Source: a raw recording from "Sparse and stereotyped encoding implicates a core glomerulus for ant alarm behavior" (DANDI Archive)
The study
The authors image odour-evoked calcium signals in the antennal lobe, the brain's first smell centre, of living clonal raider ants (Ooceraea biroi). They give alarm pheromones, general odorants or paraffin oil (negative control) and ask how alarm pheromones are represented across glomeruli, and how alike this is between individuals.

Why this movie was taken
It is one of many recordings, from the unilateral alarm pheromone set, and was not chosen for what it shows; it may be uneventful. A worker 91-98 days into adulthood received 3% 4-methyl-3-heptanol, an alarm pheromone, from 2.3 to 7.3 s. Olfactory sensory neurons express GCaMP6s (ObirOrco-QF2, 15xQUAS-GCaMP6s), brighter when calcium rises. Two-photon imaging of the right antennal lobe; up is lateral, right is anterior, but the picture may be rotated or mirrored. Left: fluorescence, dim planes brightened. Right: largest rise among the planes over the first two volumes, black 0% or less to white +150%; falls are not shown. Tissue movement or depth drift can also cause speckle, patches or bright edges there. Maximum projection of 8 of 33 planes, 15 µm apart, 35-140 µm deep, so signals between planes may be missed. Sideways movement was corrected plane by plane. 40 frames, about 1.2 s apart, 0 to 47.18 s; 0.385 µm per pixel.

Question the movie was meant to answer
Does fluorescence change in the antennal lobe around the odour pulse and, if so, where, when and for how long?

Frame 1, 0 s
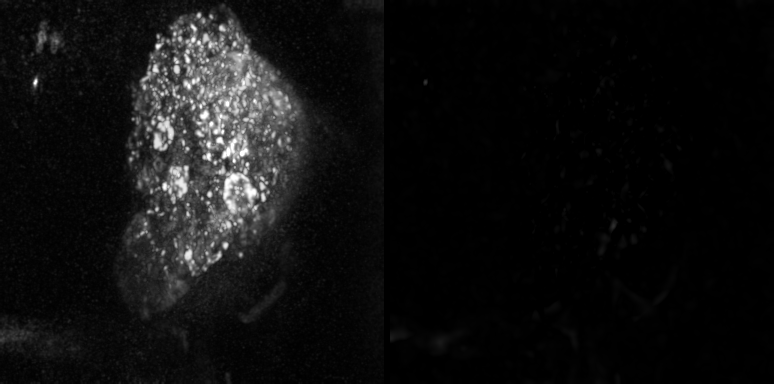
Olfactory sensory neurons of the ant's antenna send their axons into this antennal lobe, where those sharing a receptor usually converge on one glomerulus and synapse onto projection neurons and local interneurons. Clonal raider ants have roughly 500 glomeruli, an expansion that goes with their large odorant-receptor repertoire. Because GCaMP6s is driven by the Orco promoter, the signal reports calcium in the sensory axons and terminals, and the projection neurons stay unseen. When an odorant opens receptor-Orco channels in the antenna, spikes travel to the terminals, calcium enters and transmitter is released. The experiment asks which glomeruli 4-methyl-3-heptanol recruits, and whether an alarm signal uses a few inputs or many.

The lobe is at rest, 2.3 s before the odour. Sensory axons fill it with resting fluorescence, densely studded with bright puncta and a few larger rosette-like clusters, while one end of the lobe is dimmer. The puncta are probably axonal swellings or indicator accumulations; the rosettes, about 10 µm across, could be single glomeruli outlined by their terminals. Brightness alone does not mean activity. The change map is nearly black, with only faint specks and streaks, some outside the lobe, as expected from noise and slight movement because this volume helps define the baseline. No glomerulus stands out as active.

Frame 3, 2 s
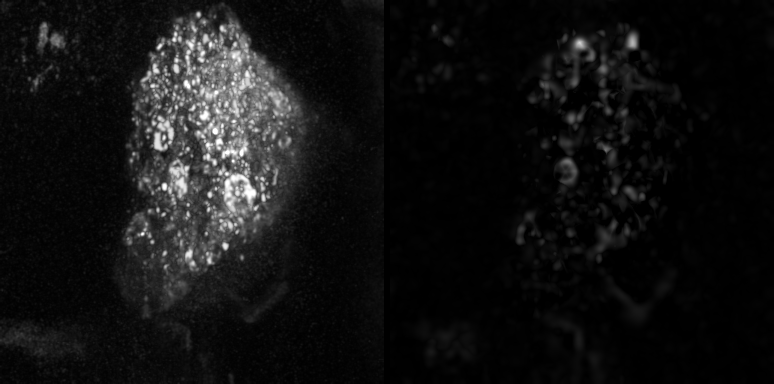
The brain has probably shifted in depth just as the odour valve opens (this volume is timed at about 2.4 s, the pulse at 2.3 s), so a sensory response cannot yet be separated from movement. The change map lights up with scattered spots, arcs and a small ring throughout the lobe, the two strongest at the end opposite the dim region. Its darkness at 0 and 1 s is partly built in, because those volumes set the baseline, but the raw fluorescence also changes more between 1 and 2 s than between 0 and 1 s. At the same time the rosettes change outline, a cluster of puncta comes into view beside the dim end, and weak signal also appears outside the lobe. Calcium entering axon terminals should brighten whole glomeruli without redrawing them, so different slices of the same axons have probably moved into the imaged planes.

The ant may have moved in reaction to the odour or air pulse, or by chance; a repeat trial in this ant also jolted as the valve opened. The two brightest spots could include early calcium entry; if so, they should keep their place and brighten as the odour continues.

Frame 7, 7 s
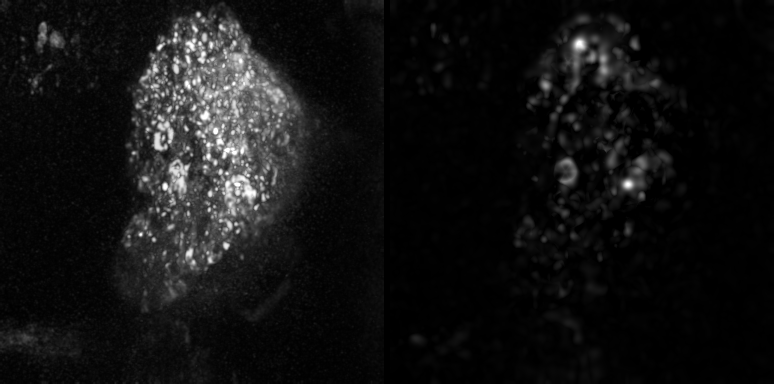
The strongest candidate for a real odour response is one small site at the end of the lobe away from the dim region. It had already brightened at 2 s, rises to about 120% above baseline by 4 s and holds its place at 100 to 120% through 7 s, almost the whole pulse. A fainter curved strand leading away from it, perhaps a bundle of sensory axons, stays 30 to 40% brighter over the same volumes. Sustained firing of sensory neurons sharing one receptor could keep calcium high in their axons and terminals like this. A lasting depth offset that began as the valve opened could look the same, so decay after the odour would favour calcium.

The site's former partner fades, returns and fades again, so it is probably movement. A new spot lies in the large rosette, strong at 5 and 7 s but weak at 6 s, while the rosette's outline is redrawn. A ring farther across the lobe and a rod outside it also come and go, so the brain is probably still shifting in depth. Calcium may contribute to the rosette spot, but GCaMP6s's slow decay makes such flicker unlikely to be calcium alone. Most of the lobe shows no sustained rise, arguing against broad, strong recruitment in the sampled planes.

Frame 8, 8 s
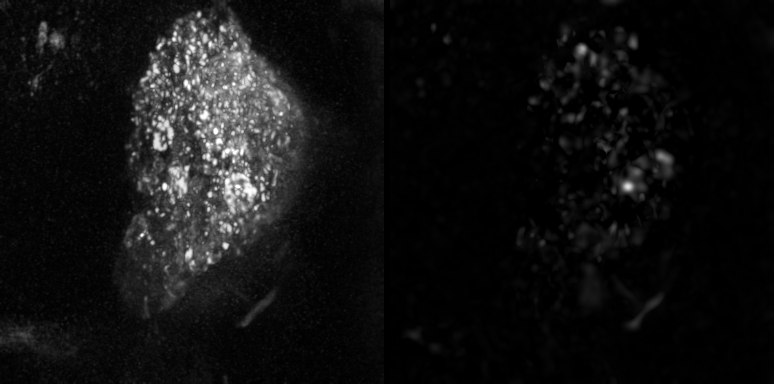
The odour has been off for about a second, and the favoured site at the end of the lobe away from the dim region has lost most of its signal in one volume, from about 120% to 20% above baseline; the strand leading from it disappears too. If its sensory neurons stopped firing as the pheromone cleared, terminals would pump calcium out and GCaMP6s would dim, so the drop fits a response locked to the odour. It is weak proof, though. So complete a fall in 1.2 s is steep for this slow indicator, and what remains is a dimmer spot about 2 µm away rather than the same spot fading. The brain probably shifted again in the same second, partly back toward its resting depth: the ring across the lobe vanishes, the rod outside the lobe reappears, and the outline of the dim end changes.

The spot in the large rosette stays strong and in place, while a neighbouring patch nearer the lobe's edge brightens. Lingering calcium or odour could hold the spot up, but its earlier flicker and the concurrent movement leave a depth offset at least as likely. The rest of the lobe shows no broad response to odour offset.

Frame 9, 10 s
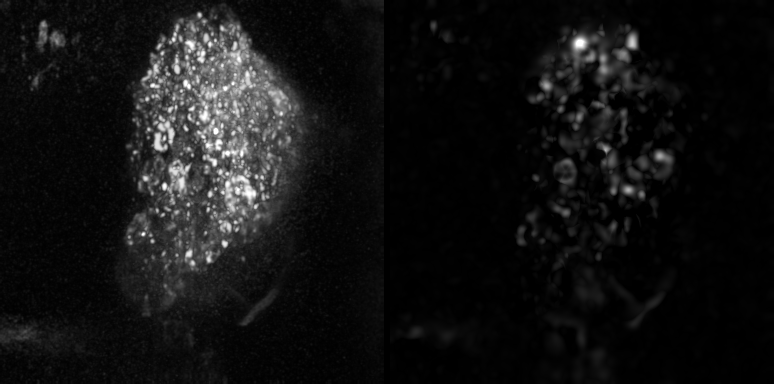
The brain has probably moved in depth again about 2.4 s after the odour ended, and this weakens the case for the favoured response site. Signal there, at the end of the lobe away from the dim region, rebounds in one volume to at least its strength during the pulse and in the same place, so the displaced remnant at 8 s was probably another slice. Its former partner brightens too, and the strand partly returns. The drop at 8 s therefore now looks more like movement than calcium clearing after the pulse.

The same volume brings scattered spots across much of the lobe, a ring partway across it, and weak signal beyond the dim end, while the spot in the large rosette fades as the rosette's outline is redrawn. Sensory axons firing at odour offset, or odour lingering in the antenna, could raise calcium late. Neither readily explains rings, edges and signal outside the lobe changing together. The patch between the rosette and the lobe's edge persists, but its shape changes, so calcium there remains only a possibility.

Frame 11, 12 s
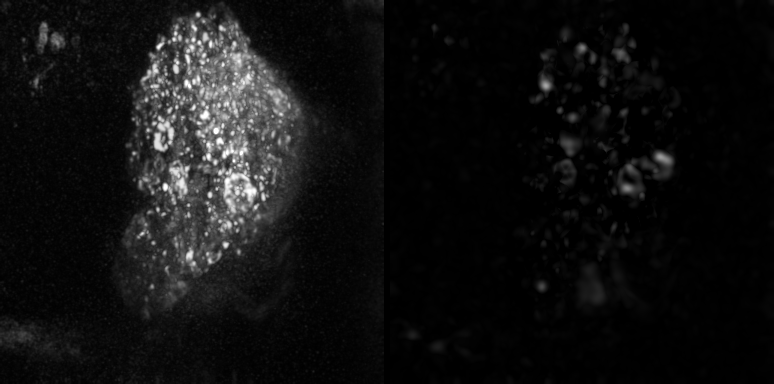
The brain has probably slid back toward an earlier depth by 12 s, nearly 5 s after the odour ended; the lobe now resembles its resting view more than in any volume since the odour began. The 10 s pattern persists at 11 s, with an added arc beyond the dim end and a patch at the lobe's margin. One volume later, most scattered spots, that arc and the rod outside the lobe fade together. Sensory terminals clearing calcium would not dim non-lobe structures in step, so movement explains most of this loss. The formerly favoured site at the far end fades in the same volume, leaving the same displaced remnant as at 8 s, and its strand is gone, weakening its case further.

The patch between the large rosette and the lobe's edge outlasts this shift, and the rosette now brightens as a nearly complete ring with one strong spot. Sustained calcium in a few axon terminals could do this, perhaps with lingering odour. However, the rosette's sharper outline suggests that a different slice of it is being imaged, so a lasting depth offset remains at least as likely.

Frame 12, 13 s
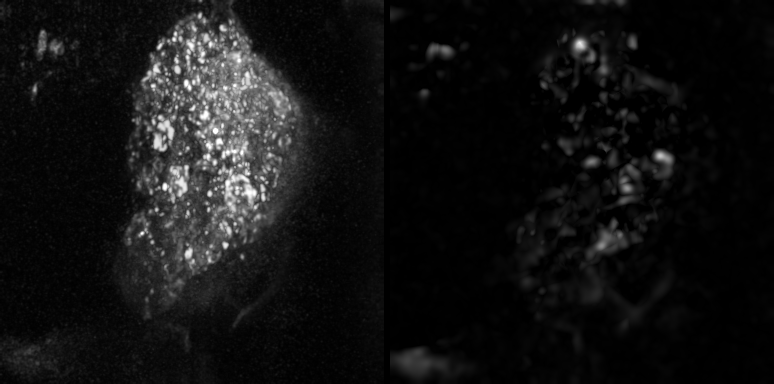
The brain has probably made another, larger depth movement almost 6 s after the odour ended, so this volume shows little that can be assigned to sensory neuron firing. Beyond the dim end, a faint loop gives way to thin, straight processes, perhaps nerve fibres or tracheae. Signal rises together in the separate cluster beside the lobe, in the distant tissue past the dim end and in patches near the lobe's border there. Odour-driven calcium in receptor axons would not bring new structures into view outside the lobe.

Within the lobe, the large rosette's ring breaks into fragments, and a smaller rosette near the opposite margin also loses its ring shape. This supports different slices of the same axons being imaged. The formerly favoured site at the end away from the dim region recovers in the same volume, from about 20% to 100% above baseline, and is equally suspect. Only the patch between the large rosette and the lobe's edge keeps its place and strength; lasting calcium there remains possible, but its start around odour offset makes it a poor match to the pulse.

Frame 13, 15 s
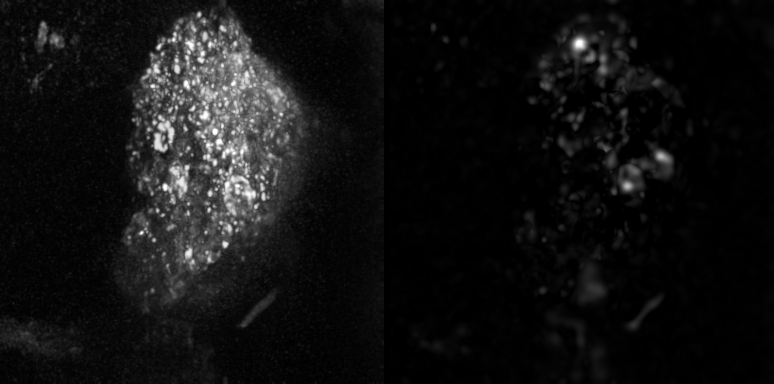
The brain has probably slid back from the 13 s excursion, about 7 s after the odour ended, to a view closer to that at 4 to 5 s, during the odour, than to that at 12 s. The separate cluster beside the lobe, the distant tissue past the dim end and the patches at the lobe's nearby border all lose signal together, the thin processes are replaced by the rod, and the large rosette regains its ring and strong spot. Sensory terminals clearing calcium would not bring back an earlier set of structures inside and outside the lobe, so this reversal supports movement.

The formerly favoured site at the end away from the dim region strengthens in place and is now as bright as during the pulse. It has dimmed only at 8 and 12 s, when the lobe came back toward its resting view. A depth offset that began at 2 s explains this better than calcium entering, clearing and entering again. The patch beside the rosette persists, and a diffuse patch beside the dim end has brightened along with it since 7 to 8 s. Late calcium in a few axons is possible, but this shared slow rise fits depth drift at least as well.

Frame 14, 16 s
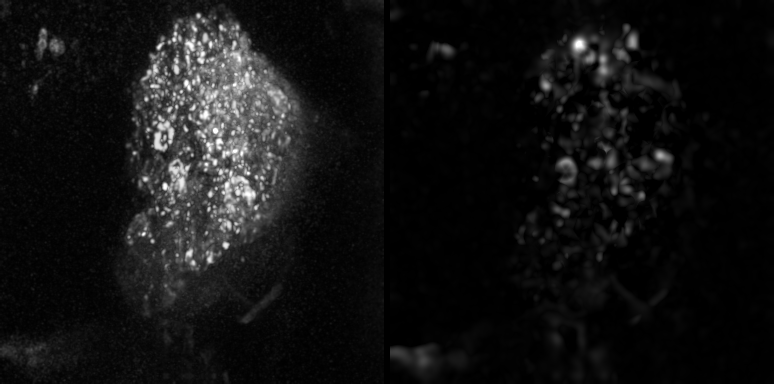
The brain has probably moved in depth again, more than 8 s after the odour ended, toward a view resembling that at 11 s. The separate cluster beside the lobe and the distant tissue past the dim end regain signal together, and thin processes join the rod in a V. Within the lobe, the large rosette loses its ring and strong spot in one volume, while the smaller rosette near the opposite margin appears as a ring. Sensory terminals clearing calcium in one glomerulus and filling in another would not redraw both rosettes or change tissue outside the lobe, so different slices of the same axons explain this swap better.

The bright site at the end away from the dim region barely changes through this shift, and the patch beside the large rosette dims only slightly. Structures extended in depth would tolerate such small shifts. Lasting calcium in a few axons remains possible, but the first site shows no decay 8 s after the odour, and the second began around odour offset, so neither matches the pulse well.

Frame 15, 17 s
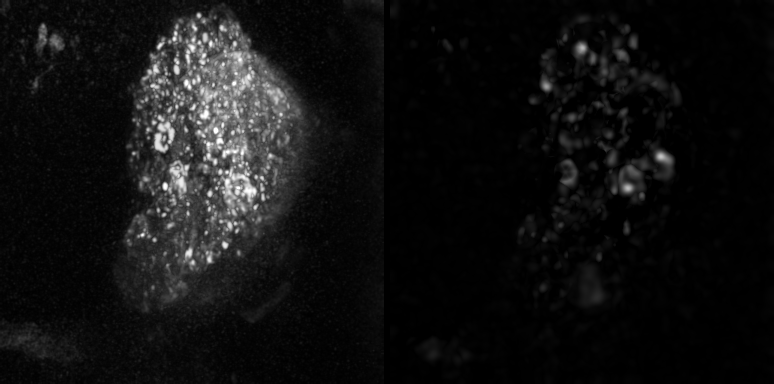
The brain has probably slid back from its 16 s position, some 10 s after the odour ended, to a view close to that at 12 s. The separate cluster beside the lobe and the distant tissue past the dim end lose most of their signal, the V of thin processes disappears, and the diffuse patch at the dim end's border regains strength. In the same volume the large rosette regains its ring and strong spot, as at 15 s. Receptor axons firing again could refill that rosette with calcium, but its repeated pairing with changes outside the lobe points to different slices of the same axons.

The smaller rosette keeps a weaker ring, so the two rosettes do not simply alternate. The bright site at the end away from the dim region falls to about a third, leaving the same displaced remnant as at 8 and 12 s. Falling calcium would not move the spot, so another slice is likelier. The patch beside the large rosette brightens slightly in place and remains the steadiest candidate for lasting calcium, though it began too late to match the pulse well.

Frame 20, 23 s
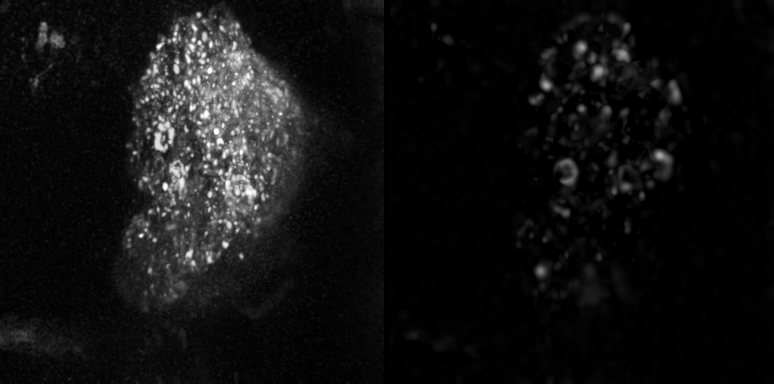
The brain has probably kept shifting in depth between 17 and 23 s, 11 to 16 s after the odour ended. The bright spot at the end away from the dim region strengthens at 18 s, dims at 21 s, returns at 22 s and dims again. Both 18 and 22 s also bring up processes and distant tissue beyond the dim end. Renewed sensory firing could refill terminals, but would not reveal those structures, so this spot now looks mostly like movement.

The large rosette's strong spot fades more gradually, while the smaller rosette's ring wavers and ends brighter. Calcium clearing could cause the first, but slow drift through the axons explains both. A patch at the lobe's margin, persistent from 19 s, and a spot near the dim end at 22 to 23 s appear too late to match the pulse.

The patch beside the large rosette holds with little change. Without continued firing, GCaMP6s should decay well within this time, so its persistence increasingly favours a lasting depth offset.

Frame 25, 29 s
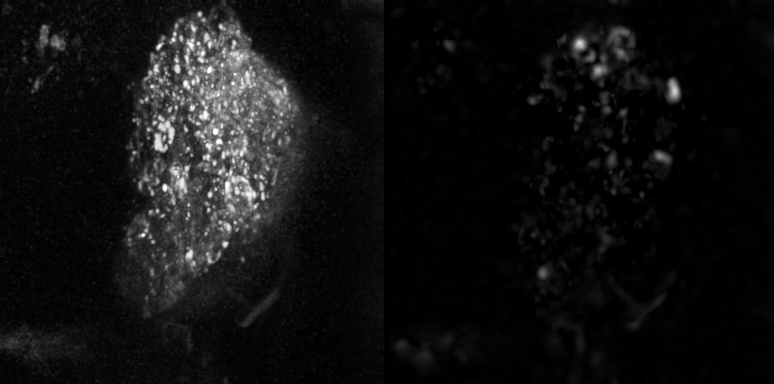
The brain has probably kept jolting in depth between 23 and 29 s, 16 to 22 s after the odour ended. The smaller rosette's ring vanishes at 24 and 25 s, returns at 27 and 28 s, then vanishes again, and it is missing when the rod outside the lobe is clearest. Sensory terminals would not clear and refill with calcium in step with that rod, so different slices of the same axons explain this swap better.

The bright site at the end away from the dim region strengthens at 25 s and holds through 28 s at about the level seen during the pulse, while the rod fades and the ring returns. It is therefore less tightly tied to these jolts than my 23 s note suggested. Spontaneous firing in a few axons could do this, but so could slow drift. Returning to full strength this long after the odour, it is not a simple pulse response.

The patch beside the large rosette weakens by 29 s, while the patch at the lobe's margin roughly doubles, from about 45% to 85% above baseline. Slow calcium loss could dim the first and slow calcium gain brighten the second, but drift fits both.

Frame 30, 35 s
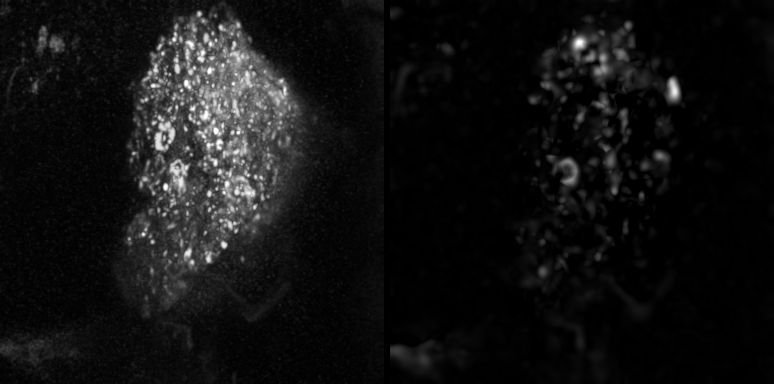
The brain has probably kept shifting in depth, now 22 to 28 s after the odour ended, and nothing here looks like a new sensory response. The smaller rosette's ring is faint at 30 to 33 s, nearly gone at 34 s when the rod is clear again, then at its strongest of this interval at 35 s. In that last volume the rosette opens into a sharp hollow outline, its neighbour's centre clears too, and the rod gives way to a V of processes. Axon terminals refilling with calcium would not remodel both clusters and non-lobe structures within a second, so another slice through them is likelier.

The patch at the lobe's margin holds through these shifts. The bright site at the end away from the dim region dips at 30 s, then climbs from about 80% to 120% above baseline by 34 to 35 s. Tonic or renewed firing in a few axons could do this, but so could slow drift, while the spot near the dim end fades. The patch beside the large rosette stays dim but present, without the steady decay that clearing calcium should give.

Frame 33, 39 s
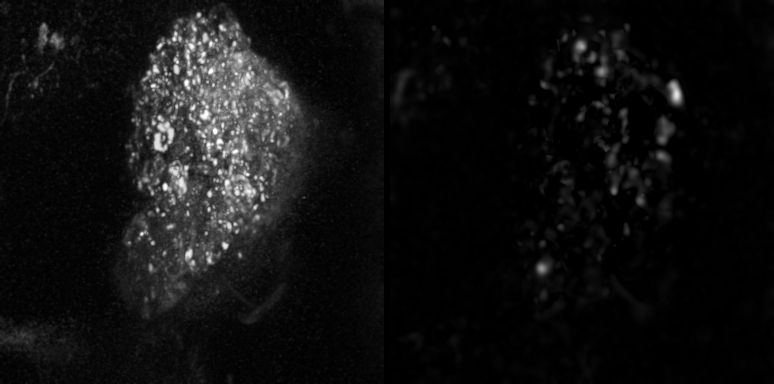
The brain has probably jolted in depth once more by 39 s, about 32 s after the odour ended. The smaller rosette keeps its ring through 38 s, then loses it in one volume as its hollow outline blurs and the V beyond the lobe gives way to the rod. The ring has been lost alongside a clear rod before, so a different slice of the same axons is likelier than abrupt calcium clearance. Near the separate cluster outside the lobe, a thin curved process brightens sharply at 36 and 38 s, then dims at 39 s. It could be a neurite filling with calcium, but a process drifting through an imaged plane would look the same.

A new patch strengthens at 38 s between the marginal patch and the one beside the large rosette, and outlasts the jolt. Spontaneous firing in a few sensory axons could cause it, but so could slow drift, and it is too late for a simple pulse response. The bright site at the end away from the dim region fades gradually, which either process could explain. The marginal patch still holds, while the spot near the dim end brightens, dims and brightens again, as expected from movement.

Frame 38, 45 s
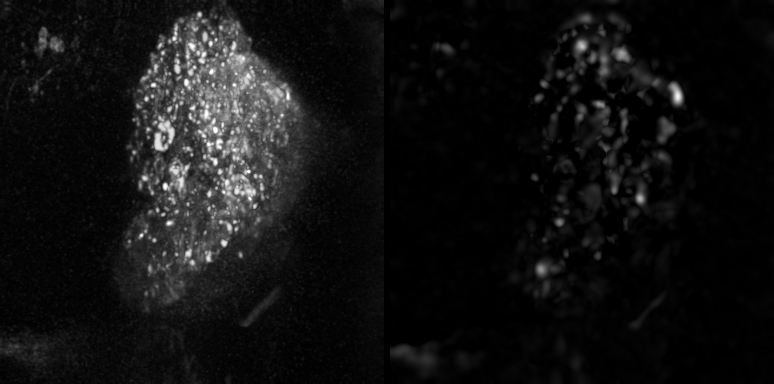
The brain has probably kept rocking in depth from 39 to 45 s, up to 38 s after the odour ended, and the smaller rosette shows it most clearly. Its ring returns at 40 s, weakens at 41 s, peaks at 42 s and is nearly gone by 44 s, strengthening when the rod outside the lobe fades and weakening when the rod is clear. Sensory terminals would not fill and empty of calcium in step with a structure outside the lobe, so this repeated pairing further supports different slices of the same axons.

The patches along the lobe's margin and beside the large rosette persist through this rocking, the last dimly. Jolts alone do not explain them; slow drift or tonic firing in a few axons could. A second spot at the end away from the dim region, strong at 34 to 36 s but weaker since, regains strength from 42 s, and one near the large rosette brightens at 45 s as distant tissue reappears. Both are too late for a simple pulse response.

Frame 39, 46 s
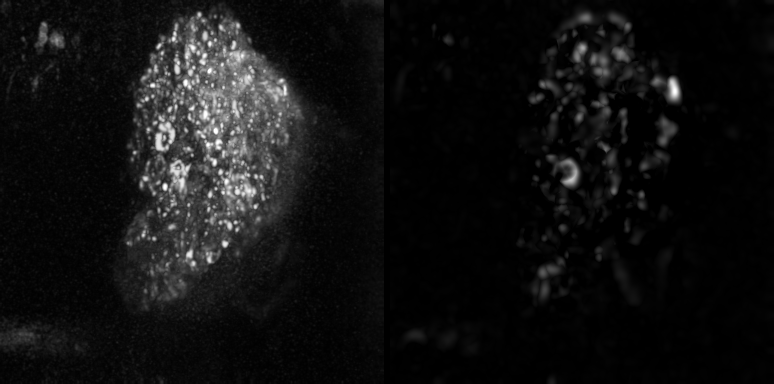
The brain has probably jolted in depth again about 39 s after the odour ended. The smaller rosette regains a strong crescent of signal in one volume as its hollow outline sharpens, the rod outside the lobe disappears and faint V-shaped processes take its place. The same swap occurred at 35 s, so re-imaging of the same axons through another slice explains the crescent better than terminals suddenly refilling with calcium.

The spot near the large rosette that brightened at 45 s is largely gone, the one near the dim end falls by about half and breaks up, and the spots at the end away from the dim region lose strength and sharpness. None of these now looks like lasting sensory firing.

The marginal patch stays strong and its neighbour holds. Tonic firing in a few axons remains possible, but persistence this long after a 5 s pulse, beginning well after it, more probably reflects slow drift.

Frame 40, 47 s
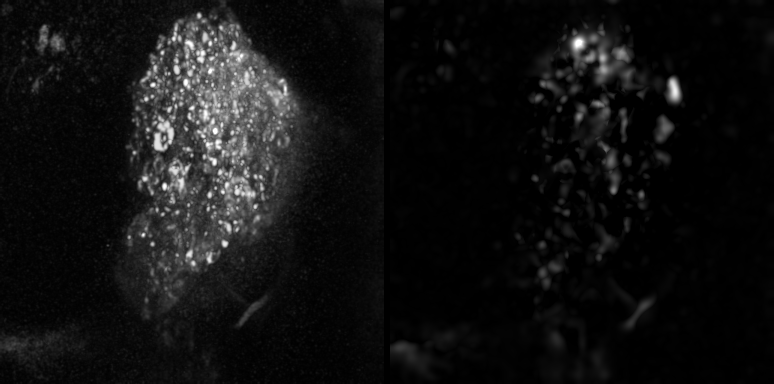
The brain has probably jolted in depth again, nearly 40 s after the odour ended. The smaller rosette loses its crescent of signal in one volume as its hollow outline blurs, the rod outside the lobe returns, and distant tissue past the dim end reappears. This again fits a different slice of the same axons better than terminals emptying of calcium. The early candidate at the end away from the dim region brightens sharply in the same volume, from about 30% to 130% above baseline, at least as strong as during the pulse and in nearly the same place. Spontaneous firing could do this, but the shared timing and its history of such swings favour movement.

The marginal patch and its neighbour barely change through the jolt, so slow drift or tonic firing remains unresolved there.

The movie ends without a clear pulse-locked response. The early candidate held through most of the pulse but returned repeatedly afterwards and was never separable from movement. Broad, strong recruitment looks unlikely in these planes, as expected for this pheromone, which activates only a few glomeruli in these ants [PMC11265976]; weak, movement-masked or between-plane responses cannot be excluded.

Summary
Sensory neurons of the ant's antenna send Orco-positive axons into the antennal lobe, where spikes admit calcium into their terminals and GCaMP6s brightens. At 0 s the axons rest, filled with bright puncta and rosette-like clusters. At 2.4 s, as the odour valve opens, scattered spots, arcs and rings appear while rosettes change outline and structures outside the lobe change too, so the brain probably shifted in depth. One site at the end away from the dim region brightens at 2.4 s, stays about 100 to 120% above baseline from 4 to 7 s, drops at 8 s to a remnant about 2 µm away, then rebounds in its original place at 10 s. It keeps swinging like this, reaching about 130% at 47 s. For the remaining time the brain probably keeps rocking and slowly drifting. The smaller rosette's ring waxes and wanes, often opposite to a clear rod outside the lobe, as at 35 and 47 s. The lobe never regains its 0 s form, suggesting a lasting depth offset. A marginal patch appears at 19 s, builds until about 30 s and lasts to the end.

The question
This movie answers the question only partly. Fluorescence does change within the lobe, starting at 2.4 s and lasting to 47 s, but no change can be confidently assigned to the odour. The strongest candidate, at the end away from the dim region, spans 2.4 to 7 s, with a fainter strand leading from it. Both drop at 8 s, but the site returns to full strength at 10 s and many times later, and dims when the lobe comes back toward its resting view, so a depth offset explains it better. A spot in the large rosette, strong at 5, 7 and 8 s, is also roughly timed to the pulse, but flickers at 6 s and returns at 15 s. Later signals, including the marginal patch, begin too late for a simple pulse response. No broad, strong, sustained recruitment appears in the sampled planes, as expected for a pheromone known to activate only a few glomeruli [PMC11265976]. Weak, brief, movement-masked or between-plane responses, and inhibitory falls, cannot be excluded.

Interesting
1. Sensory axons carry dense puncta and hollow rosettes about 10 µm across at rest. The puncta could be axonal swellings or indicator aggregates; the rosettes could be single glomeruli outlined by terminals. I am confident of the structures, not their nature, and other workers of similar age show them too. A calcium-independent membrane label with a glomerular counterstain, and electron microscopy, would test this.

2. The brain probably moved as the valve opened. The ant may have reacted to the pheromone or to the air pulse: a repeat trial in this ant also jolted in this volume, but one with another alarm pheromone did not, and shifts occur throughout, so chance remains possible; confidence is low. Repeated paraffin oil and pheromone trials, with muscle recordings or video of the antennae and body, would separate these.

3. The marginal patch builds from 19 to about 30 s, then stays strong through many jolts. Tonic firing in a few sensory axons could sustain it, but slow drift is likelier: a thin curved process outside the lobe also brightens over seconds, peaks at 36 to 38 s and dims again. Imaging closely spaced planes with a calcium-insensitive red reference would distinguish them, and silencing the antenna would test whether its input is needed.

